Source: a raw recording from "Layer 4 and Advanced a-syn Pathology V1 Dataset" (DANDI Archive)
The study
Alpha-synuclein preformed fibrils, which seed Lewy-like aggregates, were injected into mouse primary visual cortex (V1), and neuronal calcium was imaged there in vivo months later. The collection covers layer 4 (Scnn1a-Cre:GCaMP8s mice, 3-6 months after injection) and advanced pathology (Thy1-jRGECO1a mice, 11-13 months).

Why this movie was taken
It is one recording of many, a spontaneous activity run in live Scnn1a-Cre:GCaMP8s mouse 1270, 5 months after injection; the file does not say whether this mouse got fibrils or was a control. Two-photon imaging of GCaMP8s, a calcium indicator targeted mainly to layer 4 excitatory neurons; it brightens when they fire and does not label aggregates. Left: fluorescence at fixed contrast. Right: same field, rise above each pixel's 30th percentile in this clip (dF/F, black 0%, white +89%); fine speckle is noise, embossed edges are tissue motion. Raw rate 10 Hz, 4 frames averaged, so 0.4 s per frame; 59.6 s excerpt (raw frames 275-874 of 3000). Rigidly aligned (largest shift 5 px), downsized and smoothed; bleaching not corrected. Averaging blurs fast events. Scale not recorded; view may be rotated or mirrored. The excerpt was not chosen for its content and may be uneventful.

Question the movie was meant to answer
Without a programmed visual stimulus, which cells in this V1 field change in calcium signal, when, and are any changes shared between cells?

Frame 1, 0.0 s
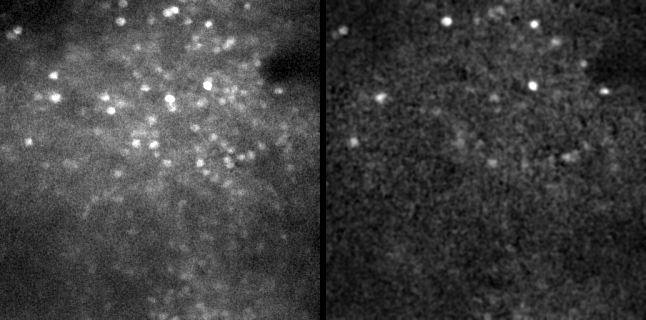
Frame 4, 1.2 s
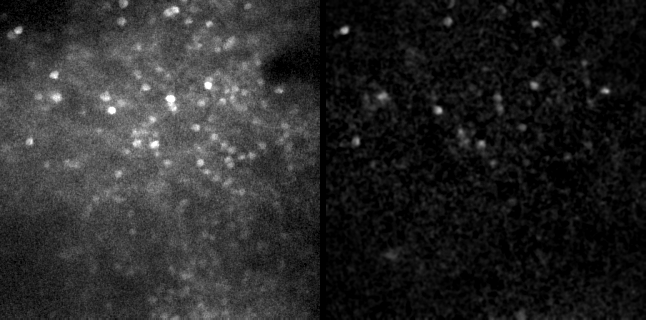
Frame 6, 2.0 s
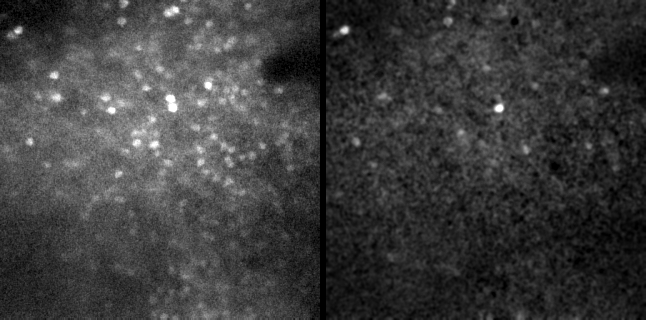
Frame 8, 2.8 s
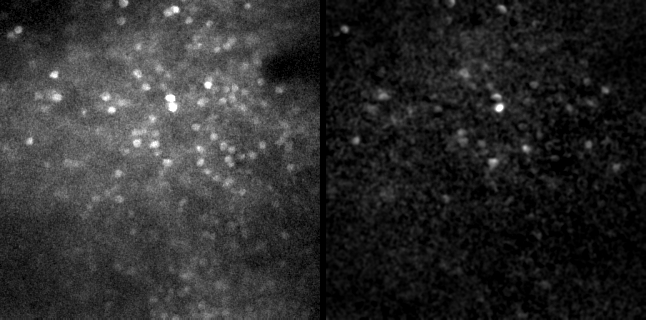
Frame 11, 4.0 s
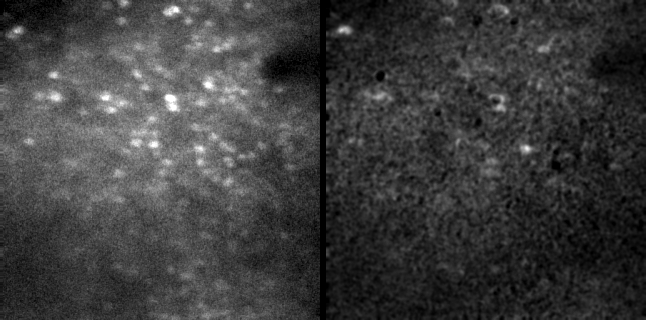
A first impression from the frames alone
Part of the opening co-active set returns about 25 s later, and both periods contain tissue movement. Seen: cells of the first 11 s, including the soma between the distant neuron and the central pair, the lower soma of the pair and the soma below it, are bright again together at 34.4-35.6 s after long low periods. Earlier counting in the notes gave seven of twelve active cells shared, where about three are expected by chance. Known: spontaneous cortical activity can reuse ensembles, and movement or arousal changes V1 activity. Inference: this could be a behaviour-linked layer 4 assembly re-entered when the animal moves. The rival is a tissue position that brings the same cells into better focus. One recurrence cannot separate these.

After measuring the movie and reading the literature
Some visual-cortex cells brighten together again during movement
In one minute of recording from one mouse, 10 of the 25 visual-cortex cells that were bright in the first ten seconds were bright together again at about 34-36 seconds, both times while the brain was shifting, and the film cannot tell whether behaviour drove them or a change of focus contributed.

Two things needed to explain this movie could not be measured: what the mouse was doing, and the depth of the imaging plane. The one available still-period test went against an independent neural pattern: none of 17 strictly still frames after the opening carries it.

What is seen is a partial return. Of 25 cells active in the first ten seconds, 10 were among the 18 active at 34.4-35.6 s, where 3-4 are expected; 15 did not return. In between, a largely different group was bright. A template of the opening scores 0.52 at the return against a null limit of 0.13, and 0.48 using unclipped cells only. It still scores 0.38 when all ten shared cells are removed, so this is a graded population pattern and not a neat ten-cell group. The first reader's count is about right; the timing is not. Cells rejoin from frame 72 to 87, and a blurred pair of frames at 85-86 creates the apparent sudden onset.

Both periods contain movement in the same direction, and the score follows shift speed (rho 0.58). Simple lateral misplacement is rejected: at matched position, 9 of 10 cells are on early and off at 14-22 s; ROI 9 is the exception. General focus is equal in all epochs, cells start and stop at different times, and the return fades over several frames. These favour real calcium activity.

Against that, somata without transients show a weak version of the same recurrence (corrected r 0.26 against 0.43; the raw interval touches zero), and the displaced part of the opening resembles the return more than the undisplaced part does. Texture between cells also follows the pattern, but it does so in all five other movies, even a nearly motionless one, so it says little about focus. A contributing depth change is not excluded. Reference decays were too scattered to help.

Cause and mechanism are untested. The claim covers one return in one movie of one mouse; the rise at 53 s is not significant. All five other movies contain some similar distant patterns, and a link to motion did not repeat, so recurrence as such is ordinary. The nearest paper opened, PMC8376248, already shows reused spontaneous ensembles in visual cortex L2/3; layer 4 locomotion responses (PMC5030095) and movement-related imaging artefacts (PMC7318612, PMC12119086) are also in print. What is left as new is a single, unproven layer 4 instance. No source paper was found. The full run with running speed and a z-stack would settle it.

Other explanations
1. Axial (z) shift bringing the same cells into focus: about 0.24 as main cause, likelier as contributor. For: opening and return share displacement direction; non-active somata correlate between opening and return at 0.17 raw, 0.26 noise-corrected (plain r 0.20, CI -0.01 to 0.39) against 0.41 and 0.43 in active ROIs, and differ between opening and B epoch (-0.29). Texture outside somata follows the soma score in main (held-out r 0.77-0.87). Against: that texture link is equally present in all five other movies (0.62-0.86), including the nearly motionless one (0.77), so it is not a focus signature; non-soma texture of the return barely resembles that of the opening (r 0.02-0.06); unequal on and off times; equal mean contrast. Not excluded.
2. Lateral displacement or registration error: about 0.03. Fails the matched-position test in 9 of 10 cells.
3. Independent slow transients coinciding: about 0.05. Shift tests give p<0.0003, but those nulls break any shared slow state and rest on one return.
4. Haemodynamic occlusion: about 0.05. Reported in GFP-only V1 neurons at locomotion onset (PMC12119086); rises of 0.2-1.0 differing between cells look too large, but there is no control channel.
5. Reactivation without behavioural drive: about 0.05. Motion was present both times.

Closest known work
Nearest: PMC8376248 (opened by passages): spontaneous ensembles in awake mouse visual cortex L2/3 exceed shuffled expectation and persist over weeks, with locomotion correlation plotted. Same: reuse of cell groups without stimulus. Differs: L2/3, many activations, measured running. Left as new here: only one further instance, in a layer 4-targeted line.
PMC5030095 (opened by passages): V1 layer 4 neurons show locomotion responses not significantly different from L2/3. Same: layer 4 and movement. Differs: the passages read report no recurring group; GCaMP6f.
PMC7318612 (opened by passages): z shifts of several microns during locomotion in V1 confound activity, and somata are less sensitive than boutons. Differs: synapses, reference volume available.
PMC12119086 (opened by passages): GFP-only neurons change at locomotion onset and their pairwise correlations rise. Differs: no recurring subset.
PMC8643497 (opened by passages): fibril-seeded mice, L2/3 somatosensory, more spontaneous and whisking-linked activity and synchrony. Differs: area, layer, known treatment.

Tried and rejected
- First extraction failed on a library keyword.
- First cross-movie null was invalid because rolling made first and last bins adjacent; replaced in a check. Its motion correlations do not use that null.
- Non-ROI texture as a focus signature: r=0.96 was inflated by filter leakage; masked it fell to 0.77-0.87; all five other movies show 0.62-0.86, so it is not specific to focus and was dropped as evidence for a z shift.
- Regression on non-soma texture plus motion explains 38% of the score; frames 89-90 remain 0.27-0.31 above the fit (residual sd 0.19), frames 87-88 only 0.09-0.15: inconclusive.
- Decay comparison with reference transients: taus 0.4 to 20 s, uninformative.
- The 53 s partial return: not significant.
- Could not be run: raw frames, pupil, running, z-stack.
- Processing: could averaging or display have made it? Four-frame averaging and smoothing blur motion into single-frame dips and give a false sharp onset at 34.4 s; clipping hides amplitudes of the brightest cells; the excerpt's own 30th-percentile baseline sets what counts as 'active', and choosing frames 1-26 because they start the clip cuts off the first epoch's onset. Right-panel damping was avoided by using the left panel. None of these makes unclipped cells return together (5 of 15 and 9, 1.48 expected), but a single-plane image cannot separate activity from depth.

